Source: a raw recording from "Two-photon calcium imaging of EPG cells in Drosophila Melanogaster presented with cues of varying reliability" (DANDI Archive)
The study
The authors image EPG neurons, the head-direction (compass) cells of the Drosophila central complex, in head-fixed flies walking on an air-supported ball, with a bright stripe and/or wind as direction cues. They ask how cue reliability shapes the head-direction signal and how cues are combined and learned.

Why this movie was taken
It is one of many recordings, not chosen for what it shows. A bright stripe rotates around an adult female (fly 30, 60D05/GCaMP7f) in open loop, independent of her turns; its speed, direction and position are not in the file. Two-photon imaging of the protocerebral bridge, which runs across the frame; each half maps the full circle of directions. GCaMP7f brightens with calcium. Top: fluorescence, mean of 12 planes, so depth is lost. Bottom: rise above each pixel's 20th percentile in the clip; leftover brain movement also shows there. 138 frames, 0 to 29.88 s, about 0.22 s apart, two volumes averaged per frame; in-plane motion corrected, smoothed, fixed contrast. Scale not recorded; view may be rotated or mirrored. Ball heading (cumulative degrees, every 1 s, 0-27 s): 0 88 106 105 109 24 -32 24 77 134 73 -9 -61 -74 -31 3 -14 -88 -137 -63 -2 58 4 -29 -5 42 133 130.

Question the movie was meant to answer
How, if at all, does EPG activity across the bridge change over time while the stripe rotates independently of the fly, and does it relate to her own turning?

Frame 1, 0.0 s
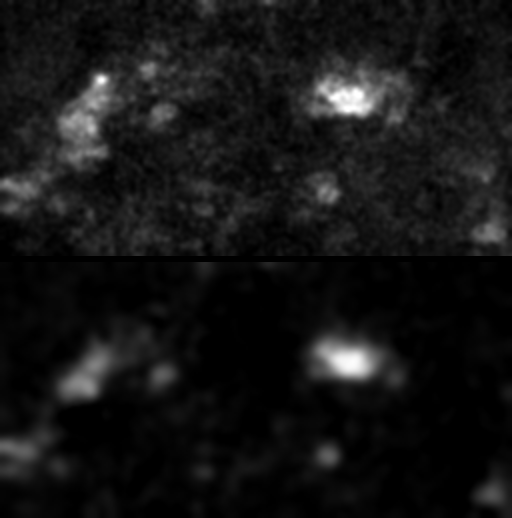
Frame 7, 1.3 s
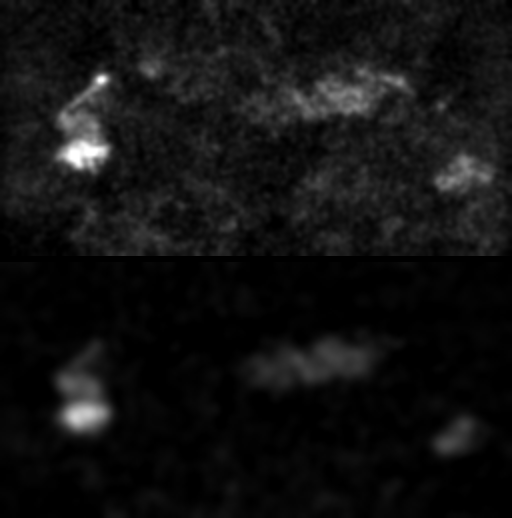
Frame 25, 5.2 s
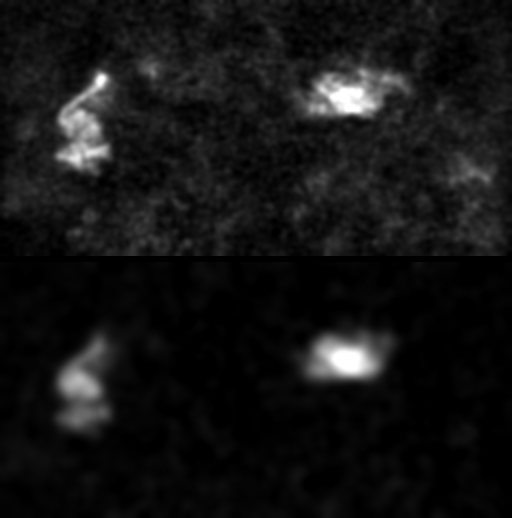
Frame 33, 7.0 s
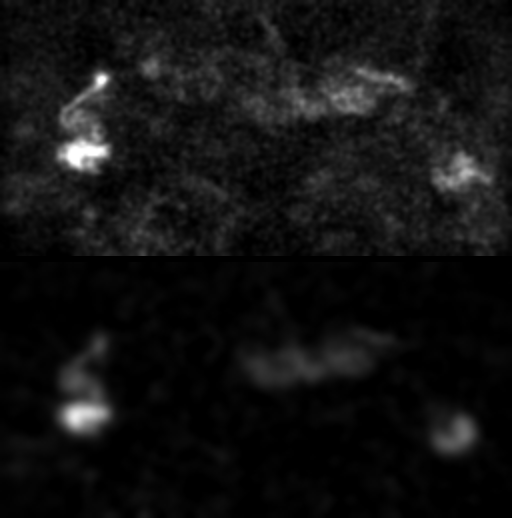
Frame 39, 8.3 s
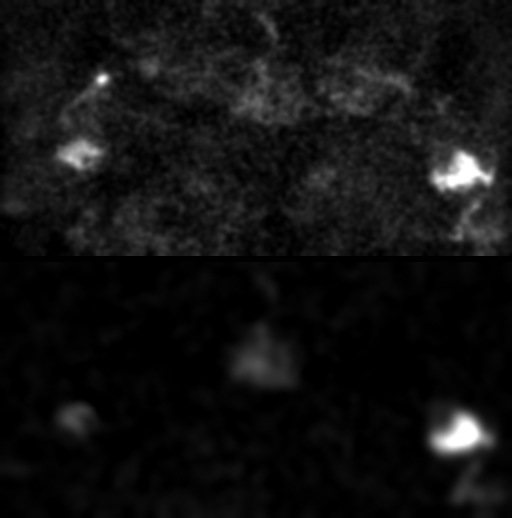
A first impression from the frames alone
The bump switches from rocking back and forth to full circling without losing its beat. Seen: in the first two cycles both copies cross the wrap point and then step back to the medial group (second half) and the more medial lateral glomerulus (first half). From about 13 s they continue the same way round, completing more than three circuits in one direction. The second half's medial group still switches on near 3.8, 9.7, 15.4, 21.2 and 26.7 s, so the rhythm continues through the change. Known from other work: visual ring neurons anchor the bump through plastic inhibitory synapses. Inference: under one steadily rotating cue the compass changes from zero net turns per cycle to one. That could happen if the cue-to-compass map at first covered only part of the circle and was then remapped, or if cue weight rose over self-motion. In the first 12 s bump steps also matched her turns, so self-motion is a rival for the early cycles. There is one switch in one trial.

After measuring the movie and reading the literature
Fly compass first rocks, then circles with stripe
While a bright stripe was rotated around a walking fly, the activity bump in her brain's compass rocked back and forth for two beats and then went all the way round once per beat; the same fly did something similar in a second trial, but later slipped back, and the cause was not tested.

What could not be tested comes first: there is no stripe trace, heading is sampled once a second on an unverified clock, and nothing manipulates plasticity. The movement of the bump is seen; its cause is not.

Two copies of the EPG bump can be followed along the bridge, and they agree. For two beats the bump moves out over roughly half the ring and comes back; from about 12.5 s it keeps going. Two of the first two cycles have zero winding and three of the next three about one turn (0.04, 0.04, 1.06, 1.03, 0.99). The medial group still switches on every 5.5-5.9 s, and glomeruli on the far side of the ring, nearly silent before 9.6 s, light up afterwards; the first passage is visible in frames 58-64. Plane averaging and excerpting cannot produce this: it shows in both halves, without baseline subtraction, in the whole recording.

Sustained bump speeds in three trials, 62.6, 92.7 and 184.5 deg/s, match the protocol's 60, 90 and 180. I infer that late circling is visual tracking; late velocity is unrelated to her turning (r = -0.15).

Early rocking is ambiguous. It mirrors her turning (r = -0.79), and her turning is itself paced near the beat throughout, so self-motion could explain both the rocking and the unbroken beat. For vision acting already: early forward half-cycles lie at 138 deg to the inferred stripe against 151-163 later, bump velocity precedes heading velocity, and fly 63's bump alternated while she did not turn. A coupling step fits unwrapped phase far better than fixed coupling, and noisy fixed coupling gives the switch in under 3% of runs. Yet the step time came from the data, an earlier fit scored on circular error hardly separated the models, the stepped model overstates early motion, late regression explains nothing, and bump height and width did not change. Rising cue weight, a filling-in map and chance slips therefore remain open.

Repeats are thin. Start-of-trial zero-net cycles followed by circling occur in 2 of 4 open-loop trials, both from fly 30. Her second trial lapses at 27.3 s, against a lasting map change. Fly 63's first two cycles decode as 0.98 and 0.96 turns, though weakly, with a zero-net third; fly 66 never locks.

The source text does not describe it; Extended Data Fig. 7 (bottom), unseen, may plot open-loop examples. Fisher et al. 2022 is the nearest paper opened: inaccurate tracking of a rotating bar that improves after dopamine pairing. What is left as new is a spontaneous winding switch within seconds, in one fly.

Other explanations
1. Early rocking is self-motion only, then visual capture (about 30%). For: early bump against heading r = -0.79, slope -0.72; step fits put early coupling at 0.01-0.3; her heading itself oscillates near the beat (5.9 s best period; 5.75 s component 77% early and 79% late at similar phase), so the beat can persist through behaviour. If later capture learned the offset from this early pairing, the offset match is also explained. Against: bump velocity correlates best with heading velocity 0.5-1 s later (r = -0.68), but clock alignment is unverified and heading ends at 27 s; fly 63's bump alternated at the stripe period while heading stayed at -1 deg. Self-motion alone cannot give the late circuits (velocity r = -0.15).
2. Fixed coupling near the locking threshold with chance slips (about 10%): at most 2.9% in a simple simulation, but real noise is unmeasured, and the lapse in the second trial fits it.
3. Stripe reversed or oscillated early (about 3%): heading rhythm kept phase, but no stripe trace.
4. Decoding, gap or projection artefact (<2%): halves agree and far-side glomeruli light later.
5. Remapping to a clearly new offset: not supported by offsets.

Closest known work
Nearest opened: PMC9729112 (Fisher et al. 2022, passages). Same: an open-loop bar that the EPG bump at first tracks inaccurately, probably through conflict with self-motion, and tracks better afterwards. Different: there the rise follows stimulated dopamine neurons, is measured as per-cycle mutual information, and lasts over 10 min; bar at 18 deg/s. Left as new: a spontaneous zero-to-one winding switch within 12 s, in 1 trial clearly and a second trial of the same fly with a later lapse. PMC12321575 (source, opened): cue weight competes with self-motion, remapping over minutes. PMC8115876, PMC7753972 and PMC4704792 are relevant leads that could not be opened, so prior reports there are not excluded. PMC10060160 (rodent drift and reorientation; abstract only).

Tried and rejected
PCA phase for fly 63 (did not wind; replaced by a geometric map). First least-squares model (negative gain; fixed and stepped coupling nearly equal in circular error), replaced by bounded evolution on unwrapped error. One-step regression: gain 0.4-0.5 and coupling 0.5-0.7 early, about 0 and 1.5 late, but late R2 about 0. Closed-loop calibration of gain and lag failed: different focal view, little turning. Bump height and width before and after: no difference; vector strength slightly lower after. Heading in rec_15981936, sampled every 1 s with a 1.95 s stripe period, is aliased and was not used.

